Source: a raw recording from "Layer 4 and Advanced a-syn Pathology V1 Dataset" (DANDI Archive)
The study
Alpha-synuclein preformed fibrils, which seed Lewy-like aggregates, were injected into mouse primary visual cortex (V1), and neuronal calcium was imaged there in vivo. The collection was made to follow layer 4 activity 3-6 months after injection and, in another mouse line, activity at an advanced stage of pathology.

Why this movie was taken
It is one of many runs, a spontaneous-activity run 3 months after injection in a live Scnn1a-Cre:GCaMP8s mouse. The file does not say whether this mouse received fibrils or was a control. Two-photon imaging shows GCaMP8s, targeted mainly to layer 4 excitatory neurons; it brightens when they fire and does not label aggregates. Left: fluorescence, fixed contrast. Right: same field, dF/F above each pixel's 30th percentile in this clip, 0% (black) to +103% (white); falls below baseline are not shown, speckle is noise, and embossed edges are motion. The clip is 59.6 s, 150 frames about 0.4 s apart, each averaging 4 raw frames (10 Hz), cut from raw frames 286-885 of 3000. Frames were rigidly aligned and smoothed; bleaching was not corrected. Scale and depth are not given; orientation may be rotated or mirrored.

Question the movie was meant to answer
Without a recorded stimulus, which cells change in brightness, when, how strongly, and are changes separate or shared across the field?

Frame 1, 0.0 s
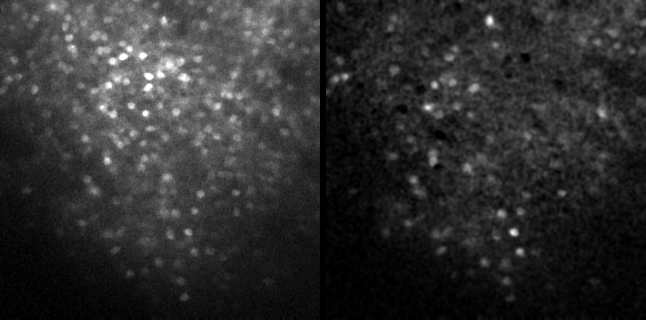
Excitatory neurons of mouse V1, mainly layer 4, fill this field as round cell bodies. These cells normally receive visual thalamic input along with dense recurrent cortical input, and they pass activity on, largely to layer 2/3. Without a recorded stimulus, their firing should reflect ongoing thalamic and cortical drive and the animal's behavioural state. Spikes open voltage-gated calcium channels, and calcium binding brightens GCaMP8s, which rises quickly and decays more slowly, so each transient summarises recent firing rather than single spikes. The run asks whether such activity arises cell by cell or across the population. Fibril-seeded synuclein could alter that balance, but this mouse's treatment is unknown and aggregates are unlabelled.

At the start, activity looks mixed and moderate. A scattered minority of somata stand clearly above their own baselines, the strongest lying far apart, while several others sit at or below baseline, appearing as dark spots beside active cells. The brightest cluster in raw fluorescence is not uniformly active, since resting brightness also depends on indicator expression, focus and illumination. A faint elevation between somata could be shared neuropil activity, but uncorrected bleaching would also raise early values. One frame cannot show whether the active cells began firing together.

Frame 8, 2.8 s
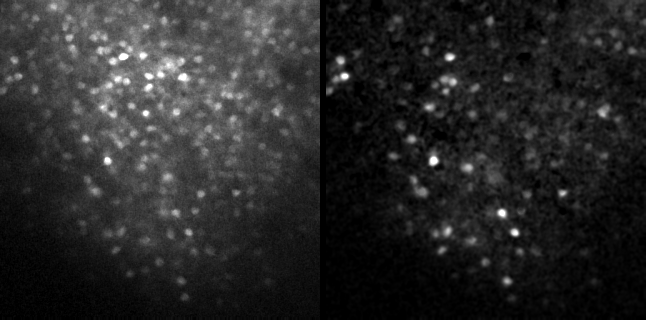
Individual neurons are being recruited one after another rather than in a single population burst. One soma in the upper cluster rises within the first 0.8 s and stays high. A neuron in the lower group is strongly up by 1.6 s, a pair at the field's edge climbs over about 2 s, and a mid-field cell that was already moderately active jumps to the display ceiling at 2.4-2.8 s. Meanwhile the cell that was strongest near the upper edge falls to about half its starting signal, with a brief rebound at 2.0 s. GCaMP8s would normally decay well within this time, so the sustained signals probably reflect repeated spiking, with calcium re-entering before it is cleared, while the fading cell has probably slowed but not stopped firing.

The haze between somata weakens as these cells brighten, so the individual rises are not a field-wide brightness change. That fall could mean less shared neuropil input, but bleaching or a small focus drift would look similar. Staggered onsets argue against one synchronous trigger, though recurrent input may still link some of these cells.

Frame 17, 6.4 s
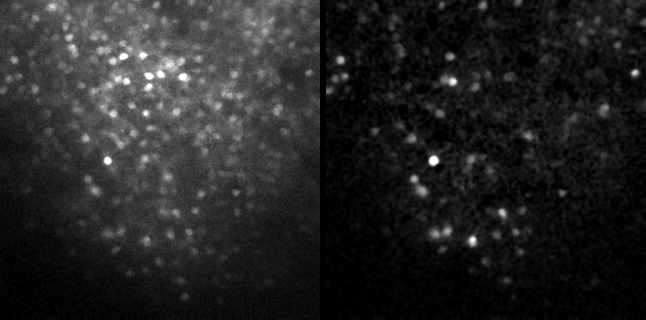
Activity is passing between individual neurons, with some winding down as others start. In the lower group, one of the two neurons that were strong at 2.8 s fades over the next 3 s, whereas the other falls less, with a renewed rise at 4.8-5.2 s. A nearby cell climbs from about 4.8 s and is among the brightest by 6.4 s. A neuron at the far edge also rises in steps from about 3.2 to 5.2 s, and stays up. The brightest soma dips slightly near 4.0 s and recovers by 4.8 s, but the background dips and recovers with it, so its firing was probably sustained rather than paused.

Time courses differ too. One mid-field neuron flares at 5.6 s and loses nearly half its signal by 6.4 s, as expected after a brief burst, whereas the upper-cluster soma noted earlier declines gradually, probably because its firing is tapering. Even in a close pair, one cell brightens at 6.4 s without its partner, so shared input, if present, does not recruit neighbours equally. The faint haze rises slightly around 4.8 s before dropping, so bleaching alone cannot explain it; weak shared neuropil input or focus drift could.

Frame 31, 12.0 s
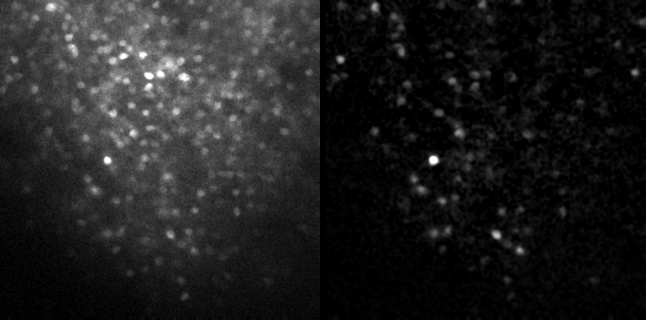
Activity keeps turning over, first through separate bursts and then through several neurons starting within about a second. At 6.8 s a neuron beside the upper cluster bursts, and a close pair below the brightest soma climbs to its peak at 7.2-8.0 s; the upper-side neuron fires again at 9.2 s as that pair declines. The lower-group cell that was strong at 6.4 s falls to near baseline by about 9.2 s, a decay consistent with calcium clearing as its firing tapers. The active upper-cluster soma also weakens, leaving the field quieter by 10.0 s. A lower-group neuron then starts at 10.4 s, a mid-field neuron strengthens through 11.2 s, and a second lower-group neuron follows at 11.2-11.6 s. The lower two gain further by 12.0 s, probably through continued spiking.

The haze also lifts at 11.2 s but is gone by 12.0 s, while these somata stay up, so a focus or background shift does not explain their rise. A brief shared input may have recruited this small subset, though their staggered onsets and chance overlap weaken that reading. It was not population-wide: many neurons stayed quiet, and the brightest soma remained at the top of the display range, where smaller changes in its firing would be hidden.

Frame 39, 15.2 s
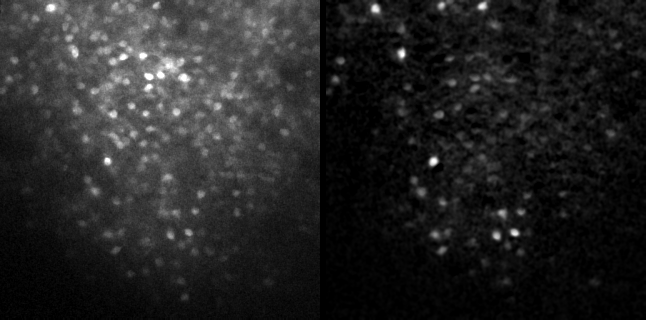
Firing in the lower group is passing from one neuron to its neighbour. One of the two cells that brightened by 12.0 s loses about a third of its signal by 13.2 s and keeps declining, while its partner dims only slightly. A cell beside them that had been among the group's strongest in the first three seconds, and quiet since about 9 s, fires again: it rises from 12.4 s and is the group's strongest by 14.8 s, with a weaker neighbour also up. Their different decays suggest that any shared start did not fix how long each cell kept spiking. The mid-field neuron that rose with them fades over about 2 s, consistent with calcium clearing as its firing tapers.

From 14.4 to 15.2 s, several neurons near the upper edge and the neuron beside the upper cluster that fired at 6.8 and 9.2 s brighten almost together as the haze lifts. This could be a shared input, perhaps linked to arousal or movement, which is known to modulate V1. However, somata look flattened and embossed at 15.2 s, when the field shifts slightly, so tissue motion probably contributes; only rises that persist once the field steadies would support renewed firing.

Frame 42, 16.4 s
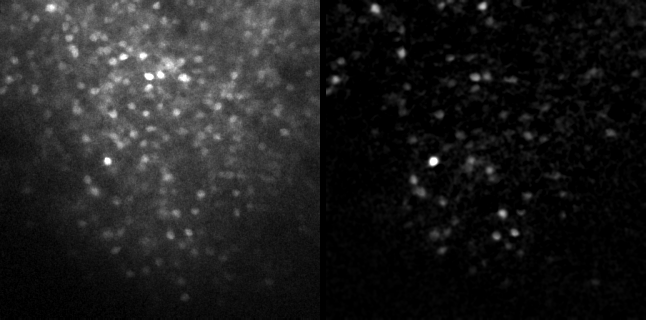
The shared lift is ending, leaving a smaller set of neurons still active. The haze stays raised through 16.0 s and is largely gone by 16.4 s. Two upper-edge somata outlast it, though dimmer, so their rises were probably real firing, whereas a third between them fades and remains uncertain. The neuron beside the upper cluster declines over about 1 s, as expected when spiking slows and calcium clears.

Recruitment continues at low level. A neighbouring pair in the brightest raw cluster rises by 15.6-16.0 s and remains elevated at 16.4 s, but flattened, embossed shapes there mean motion may inflate the change. Two mid-field neurons emerge more distinctly by 16.4 s, just as the haze drops, which favours cell-specific firing. In the lower group, one neuron peaks near 15.6 s while its two bright neighbours fade, so decay remains individual. The brief haze could be shared neuropil input, movement, or both.

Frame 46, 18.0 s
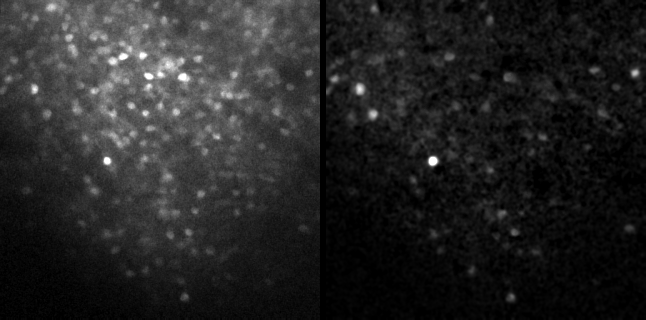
The active set turns over again: neurons recruited during the earlier lift wind down while a few widely separated cells start. The lower-group somata, the two mid-field neurons and the neuron beside the upper cluster all weaken over about 1.5 s, consistent with calcium clearing as spiking tapers. The pair in the brightest raw cluster also fades, first one partner, then the other.

Near one side, a previously quiet neuron jumps between 16.8 and 17.2 s and stays high, suggesting a burst with continued spiking. Its neighbour is only faintly up at 17.2-17.6 s, then brightens sharply at 18.0 s. The lag could reflect local recurrent drive, but one sequence cannot separate that from chance. At the opposite edge, the neuron that was active around 5-8 s fires again at 18.0 s, and a weak cell near the lower margin climbs from 17.6 s.

The haze builds over the upper field by 18.0 s, perhaps as shared neuropil input or focus drift. Since many somata fade meanwhile, it does not mark general recruitment.

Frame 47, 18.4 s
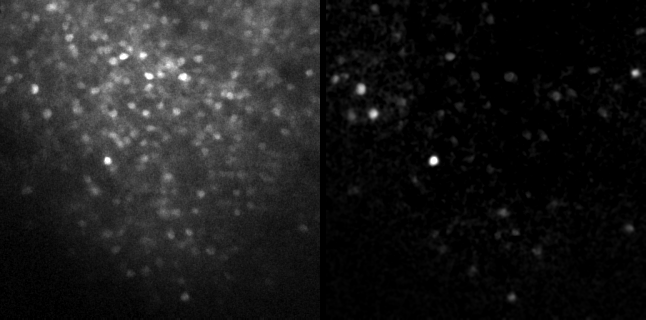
The side pair keeps firing while the background signal falls away around it. The first neuron stays high and its later-starting neighbour holds or slightly gains, so the neighbour's rise at 18.0 s was not a one-frame flicker and probably reflects continued spiking. The cell at the opposite edge and the one near the lower margin also persist, which supports real activity in both. The brightest soma remains at the display ceiling.

The haze drops within 0.4 s over most of the field but lingers around the pair. Shared neuropil input could have ended there first, since GCaMP8s can decay this quickly, but somata also shift slightly, so a small movement or focus change could account for the uneven loss. Several faint somata dim or disappear with the haze, and their earlier signal may have been partly background rather than their own firing. The persistent cells again show that strong somatic activity does not depend on the shared signal.

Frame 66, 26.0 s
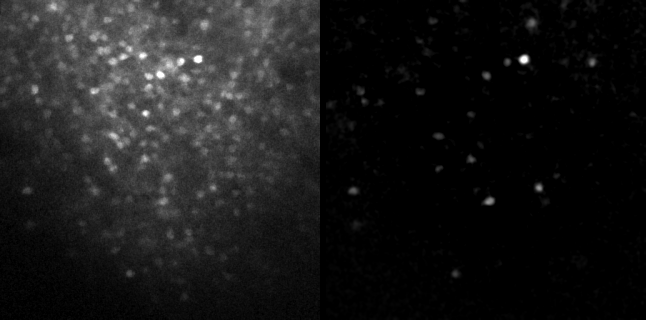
Sustained firing passes from one set of neurons to another. The soma that had stayed at the display ceiling dims by 19.6 s and is weak by 20.8 s, as expected when spiking slows and GCaMP8s releases calcium. The side pair also fades, more gradually.

Between 20.0 and 20.4 s, within a single frame, several mid-field neurons jump together in two small neighbouring clusters, the clearest joint onset so far. The haze is low at 20.8 s and the strongest cells are still detectable at 22.4 s, so a brief background or focus change is an unlikely cause. Shared local input or recurrent excitation could have recruited them together, but their onset order is not resolved. Most fade within 1-2 s, suggesting a short burst.

By contrast, a neuron beside the brightest raw cluster climbs from 19.2 to about 21 s and stays high through 26.0 s, probably through repeated spiking. A nearby soma joins it by 23.6 s, just as haze appears, but outlasts that haze. Two lower-group neurons peak separately, near 24.0 and 24.4-24.8 s. Around them the background is at its lowest yet from 22 to 26 s and many earlier active somata are at baseline; less input or a focus change could cause that, but activity remains mostly cell-specific.

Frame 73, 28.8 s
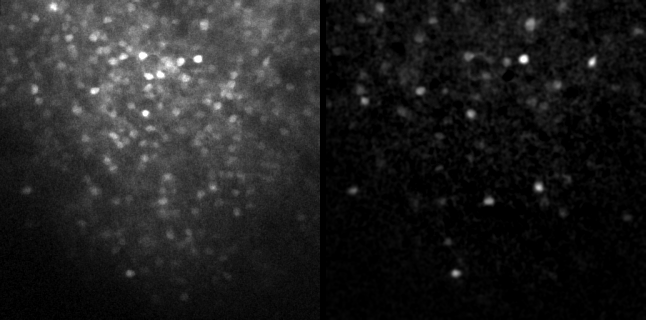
Firing is sustained in a few neurons while others exchange places, without general recruitment. The neuron beside the brightest raw cluster stays at the display ceiling throughout, so it probably keeps spiking, though changes in its rate are hidden. In the lower group, one neuron peaks near 26.8 s and weakens by 28.8 s, while its neighbour dips and then recovers its signal.

A mid-field neuron strengthens from about 27.6 s and stays up, while another below it peaks around 26.4-26.8 s and is nearly gone by 28.4 s, as expected when spiking slows and calcium clears. A lower-margin neuron, different from the one seen at 18 s, rises by 26.8 s and persists; an edge neuron, only modest before, jumps by 28.0 s and brightens further.

The haze lifts at 26.8 s, falls by 28.0 s, then returns. Because the mid-field and edge rises stand out while it is low, they favour cell-specific firing. The last lift may be shared neuropil input, but a new soma in the bright cluster appears with curved, dark-edged distortion, so motion may explain it.

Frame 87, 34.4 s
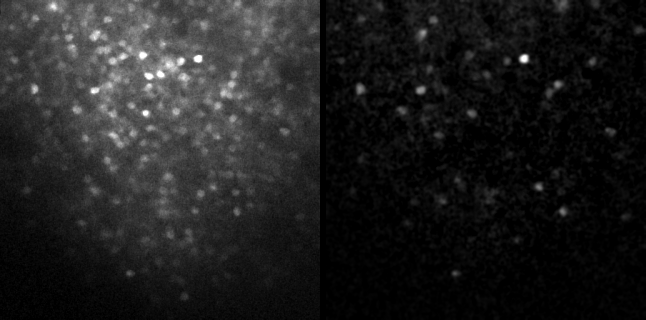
Firing moves from one small set of neurons to another over several seconds. The edge neuron that jumped near 28 s fades steadily from about 29 s, and the lower-margin neuron declines slowly from about 30 s, probably because spiking tapers. In the lower group, one long-active neuron peaks at 30.0 s, partly recovers after a dip and weakens from about 33.6 s, while a nearby cell rises to a modest level by 33.6-34.4 s. The neuron beside the brightest raw cluster stays at the display ceiling.

Onsets are partly staggered. A different edge neuron appears by 31.6 s, peaks at 32.0 s and then weakens. A neuron flanking the bright cluster builds with a dip at 31.2 s and is strongest at 32.0-33.6 s, and an adjoining soma joins by 33.6 s, possibly through shared input. An upper-field neuron jumps at 32.8 s, holds until 33.6 s and is clearly falling at 34.0-34.4 s, as after a brief burst.

The haze drops by 30.8 s, then jumps at 32.0 s, in the same frame as the edge and flanking neurons gain, and stays up until 33.6 s. During it one bright-cluster soma stands out as a dark spot. That neuron probably stayed near baseline while its surroundings brightened, though motion or focus drift remains possible.

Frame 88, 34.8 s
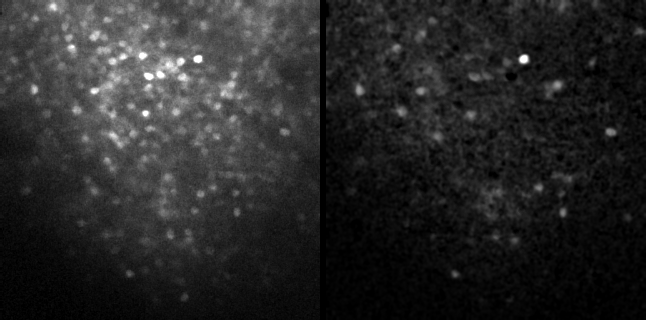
The background signal lifts by about a tenth across the field within 0.4 s, yet few neurons join it. The haze could be shared neuropil input, from axons and dendrites active together, perhaps with a change in arousal. However, a pair in the bright cluster appears with flattened, embossed outlines and some lower somata look stretched, so tissue motion or a focus shift probably contributes; somata that are otherwise quiet brighten too, though somewhat less than the neuropil.

Against this lift, only the upper-field cell clearly falls. Added background would tend to hide such a fall, so slowing spikes and calcium clearance are likely. The active mid-field and lower-group neurons hold or gain slightly, roughly as their surroundings do, so the lift says little about their firing. The edge neuron at mid-height more than doubles, well above its surroundings, which favours its own burst; a newly visible upper-side soma is less certain. The same bright-cluster soma seen dark during the previous lift is dark again, consistent with staying near baseline. The neuron beside it remains at the display ceiling.

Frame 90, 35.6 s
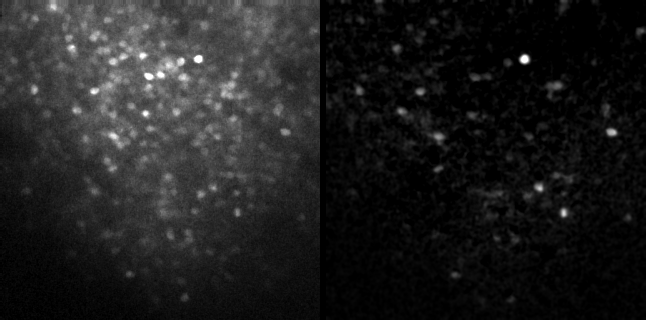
The shared lift collapses while a few neurons keep firing, again separating background from somatic activity. The haze is still present at 35.2 s, when many somata show as dark spots or shaded edges, but is largely gone at 35.6 s. Neuropil calcium could clear this fast with GCaMP8s, yet the shading suggests that tissue movement or refocusing contributed.

The mid-height edge neuron brightens by 35.2 s and stays up without the haze, which strengthens the case for its own burst. Two lower-group neurons also gain and persist, and a mid-field soma rises with a small, dimmer one below it that emerges at 35.2-35.6 s. Their survival against a falling background favours renewed spiking.

The lower-margin neuron and several somata toward the opposite side dim; losing shared background may explain part of that. The bright-cluster pair remains faint and flattened, so its activity stays uncertain. The neuron at the display ceiling persists.

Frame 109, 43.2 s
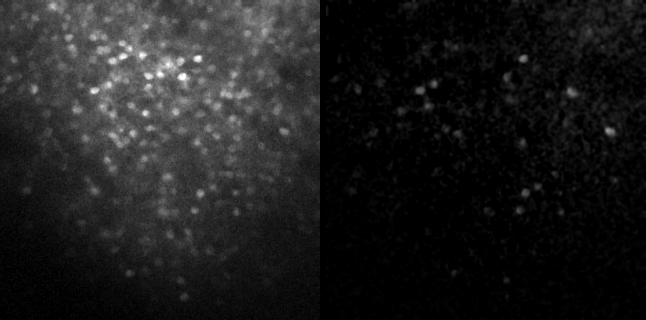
The population passes through its quietest stretch so far, after a last round of brief, separate bursts. At 36.8 s a mid-field neuron jumps beside a neighbour active since about 35 s, along with the haze around them, and both fade by 38.0 s, so local neuropil input may have helped drive the second cell. The bright-cluster neuron that had stood out dark in earlier lifts fires from 37.2 s, peaks at 38.0 s, is weaker by 39.2 s and faint by 40.4 s, as expected when a burst ends and calcium clears. In the lower group, two active cells fade while a neighbour peaks at 38.0 s.

After a haze lift at 38.8-39.2 s, almost everything falls below baseline, reaching its minimum at 40.0-40.4 s. Inactive somata and neuropil both lose about a fifth of their signal across the illuminated field. Reduced shared input could contribute, but so uniform a drop probably includes a focus or brightness change; its partial recovery by 43.2 s rules out bleaching alone.

The neuron long at the display ceiling halves in this fall, rebounds briefly at 41.6 s and settles lower by 43.2 s despite returning haze, so its firing is probably tapering. Meanwhile the mid-height edge neuron, lost by 40.0 s, fires again, and another neuron on that side rises.

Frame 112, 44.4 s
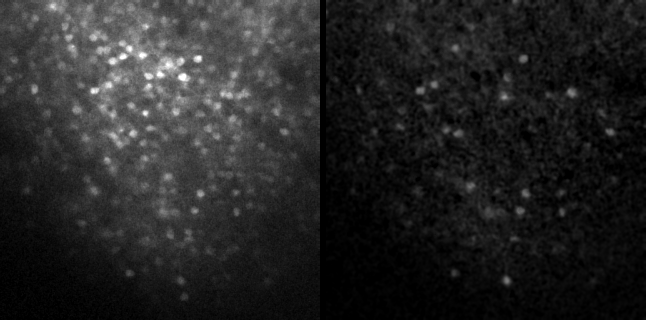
The population is coming out of its quiet stretch: a shared signal grows and a few dispersed neurons brighten above it. The haze has been recovering since about 42.4 s and spreads strongly across most of the field at 44.4 s, probably from renewed neuropil input, though a focus change could contribute. Two neighbouring bright-cluster somata stand out as dark spots, so these neurons probably stayed near or below baseline as their surroundings brightened.

A lower-margin neuron, not the one active at 27-31 s but one last active in the first seconds, climbs in steps from 43.6 s and ends well above the haze, which favours accumulating spikes. An upper-field neuron strengthens between 44.0 and 44.4 s, along with a mid-field pair. Two other somata, one below the bright cluster and one further down, appear only at 44.4 s, so their firing needs confirmation once the haze falls.

The mid-height edge neuron weakens from 44.0 s despite the added background, probably because its burst is ending. A pair on the opposite side holds nearly steady, so the shared lift does not set every cell's activity.

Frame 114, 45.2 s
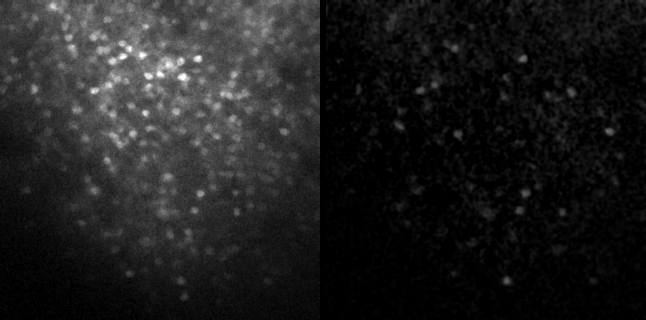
The shared signal collapses again within about 0.4 s and falls further by 45.2 s, leaving a sparse set of neurons active. GCaMP8s in neuropil can decay this fast if its input stops, though a small focus change could add to the loss.

The fall separates the two somata left uncertain earlier. The one below the bright cluster stays strong at 44.8 s, when the haze is already low, and then drops sharply by 45.2 s, which favours a brief burst of its own. The one further down fades with the haze, so much of its signal may have been background.

The lower-margin neuron persists, supporting continued spiking, and the upper-field neuron dims but survives. In the mid-field pair, one partner is nearly lost by 44.8 s while the other stays up, so their firing ends separately. A soma to the side of that pair strengthens at 44.8 s against the falling background and remains visible, probably a modest, cell-specific response.

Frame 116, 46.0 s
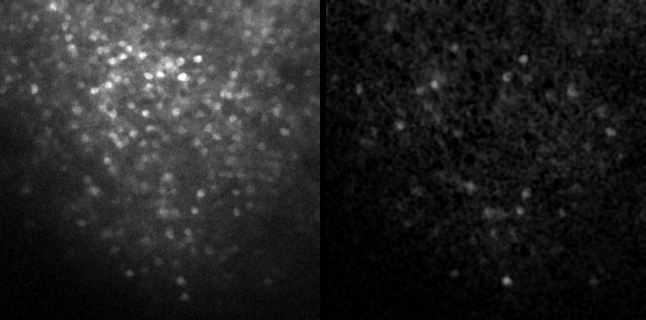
The shared signal falls to a second low and then rebounds within 0.4 s, while individual neurons follow their own courses. The haze is weak at 45.6 s and back over most of the field at 46.0 s, with several round somata left dark within it. Darkness here means that a cell is below its own baseline, not that it ignored the lift: some dark somata, including one in the bright cluster, barely change as their surroundings rise, but others brighten almost as much. Quiet somata overall rise about 8%, against 9% in the neuropil between them. Out-of-focus neuropil light entering the somata would produce this, since such contamination is substantial in V1 two-photon imaging (PMC5519560), and so would a small focus or brightness shift, so the source stays open.

A lower mid-field neuron emerges at 45.6 s, when the haze is low, and persists, which favours its own spiking. By contrast, a mid-field soma declines from 44.4 s and is weak by 46.0 s despite added background, as expected when firing stops and calcium clears. In a neighbouring upper-side pair, one cell strengthens while its partner recovers less. The lower-margin neuron stays active. A bright-cluster soma gains at 46.0 s but looks crescent-shaped, so motion may contribute.

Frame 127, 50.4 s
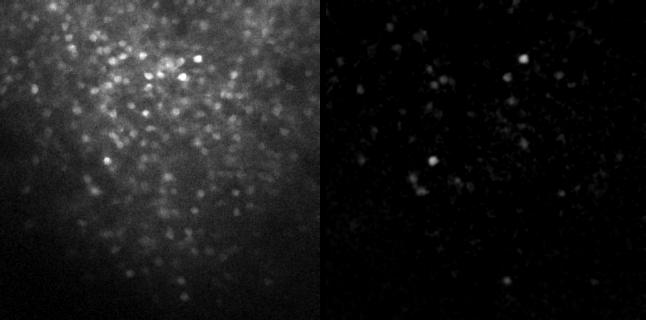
Firing is passing between neighbouring neurons, and then the shared signal falls away. Toward one side of the mid-field, a close pair rises by 47.6 s and declines gradually, consistent with tapering spikes and calcium clearance. Just above it, the neuron that had been at the display ceiling until about 19 s becomes active again, rising from about 47 s to 48.4 s and then slowly until 50.4 s, probably through accumulating spikes. Another adjoining pair, building since about 46 s, is almost lost by 50.4 s. Shared local input or recurrent excitation could have recruited these neighbours, but their durations differ.

The bright-cluster soma that looked crescent-shaped strengthens by 46.4 s and stays high through 49.2 s, so its rise was probably real firing. Its neighbour, the cell that held the ceiling for much of 21-39 s, fades to its lowest at 48.0 s, recovers by 49.2 s and is strongest at 50.0-50.4 s as the first weakens.

The haze stays raised from 46.0 to 49 s and is nearly absent at 50.4 s, recalling the low at 40.4 s. Neuropil input may have dropped, but such a uniform loss could include a focus change, which may exaggerate the lower-margin neuron's decline. The two strongest somata hold or brighten despite it, favouring cell-specific bursts.

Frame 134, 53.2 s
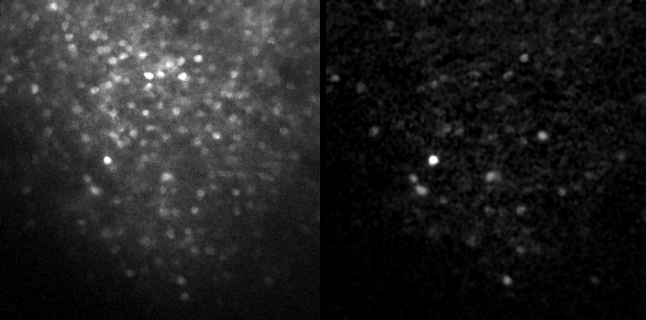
The population recovers from its second low through a regional recruitment, while the two neurons strongest at 50.4 s diverge. The side mid-field neuron that had been building climbs to the display ceiling by 52.0 s and stays there, probably through continued spiking, whereas its bright-cluster counterpart declines over about 2 s, as firing tapers and calcium clears.

Several lower-field neurons emerge between 51.2 and 52.0 s, along with haze confined mostly to that half. The lower-margin neuron, its neighbour and a mid-field soma on the opposite side outlast the haze at 52.4 s, so shared local input probably recruited real firing, though a tilted focus shift could add to the haze. The responses then separate: the lower-margin neuron persists, but the neurons around it fade. The fading side pair also rises again by 52.4 s, suggesting renewed spiking.

At 53.2 s haze returns, now including the upper field, without matching recruitment there. A lower mid-field soma brightens only then, so its burst needs confirmation.

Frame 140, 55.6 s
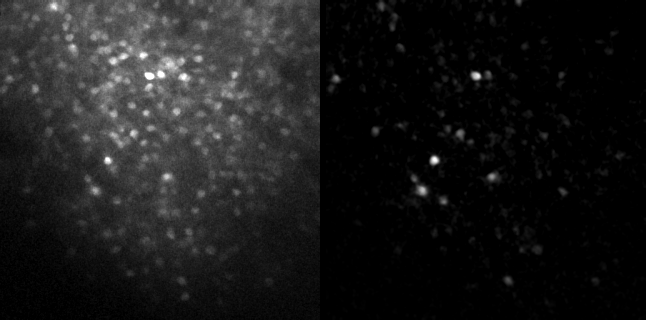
A small, dispersed set of neurons joins a brief shared lift and then outlasts it. The haze rebounds at 54.0 s, when a bright-cluster neuron jumps within 0.4 s. This neuron was only a faint crescent before, but it stays a full, bright soma through 55.6 s as the haze disappears, so its rise probably reflects sustained spiking rather than motion. One lower member of the side group also surges at 54.0 s and remains active, while its neighbour peaks then and dims sooner. The lower mid-field soma left uncertain at 53.2 s holds its signal at 53.6 s when the haze falls, peaks at 54.0 s and is still well up at 55.6 s, which supports a sustained burst of its own. Shared input could have recruited these separated cells, though chance overlap remains possible.

The haze clears from the lower field by 54.8 s while lingering above, as regional neuropil decay or a tilted focus shift would produce, and is low everywhere by 55.2 s. An opposite-side mid-field neuron fades over about 2 s as firing tapers. At 55.6 s, the bright-cluster neuron's immediate neighbour and a mid-field cell strengthen despite the low background, suggesting new cell-specific firing.

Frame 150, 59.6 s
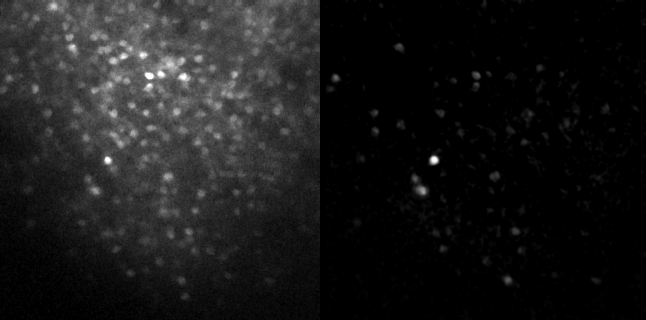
A few neurons hold their firing to the end of the clip while brief bursts finish around them. The side mid-field neuron stays at or near the display ceiling, probably through repeated spiking, and its lower companion stays active at a lower, varying level. The bright-cluster neuron dims steadily from 55.6 to 57.6 s, as expected when spiking slows and calcium clears. Its neighbour peaks at 56.4 s and is nearly gone by 57.6 s, and the mid-field cell that was up at 55.6 s also fades, so both bursts were short.

An upper-side neuron appears by 56.8 s, stays bright when the haze vanishes at 57.6 s, peaks at 58.0 s and weakens after 58.8 s, which favours its own burst. The haze rises around 56.8 and 58.8 s with little matching recruitment: an edge neuron is strongest close to both lifts, and a side neuron fires only around the second.

Across the minute, somatic activity is mostly sparse and staggered, with occasional small co-active groups beneath a shared, ambiguous background, and fewer neurons stand out after about 39 s than at the start. This clip alone cannot link that pattern to synuclein.

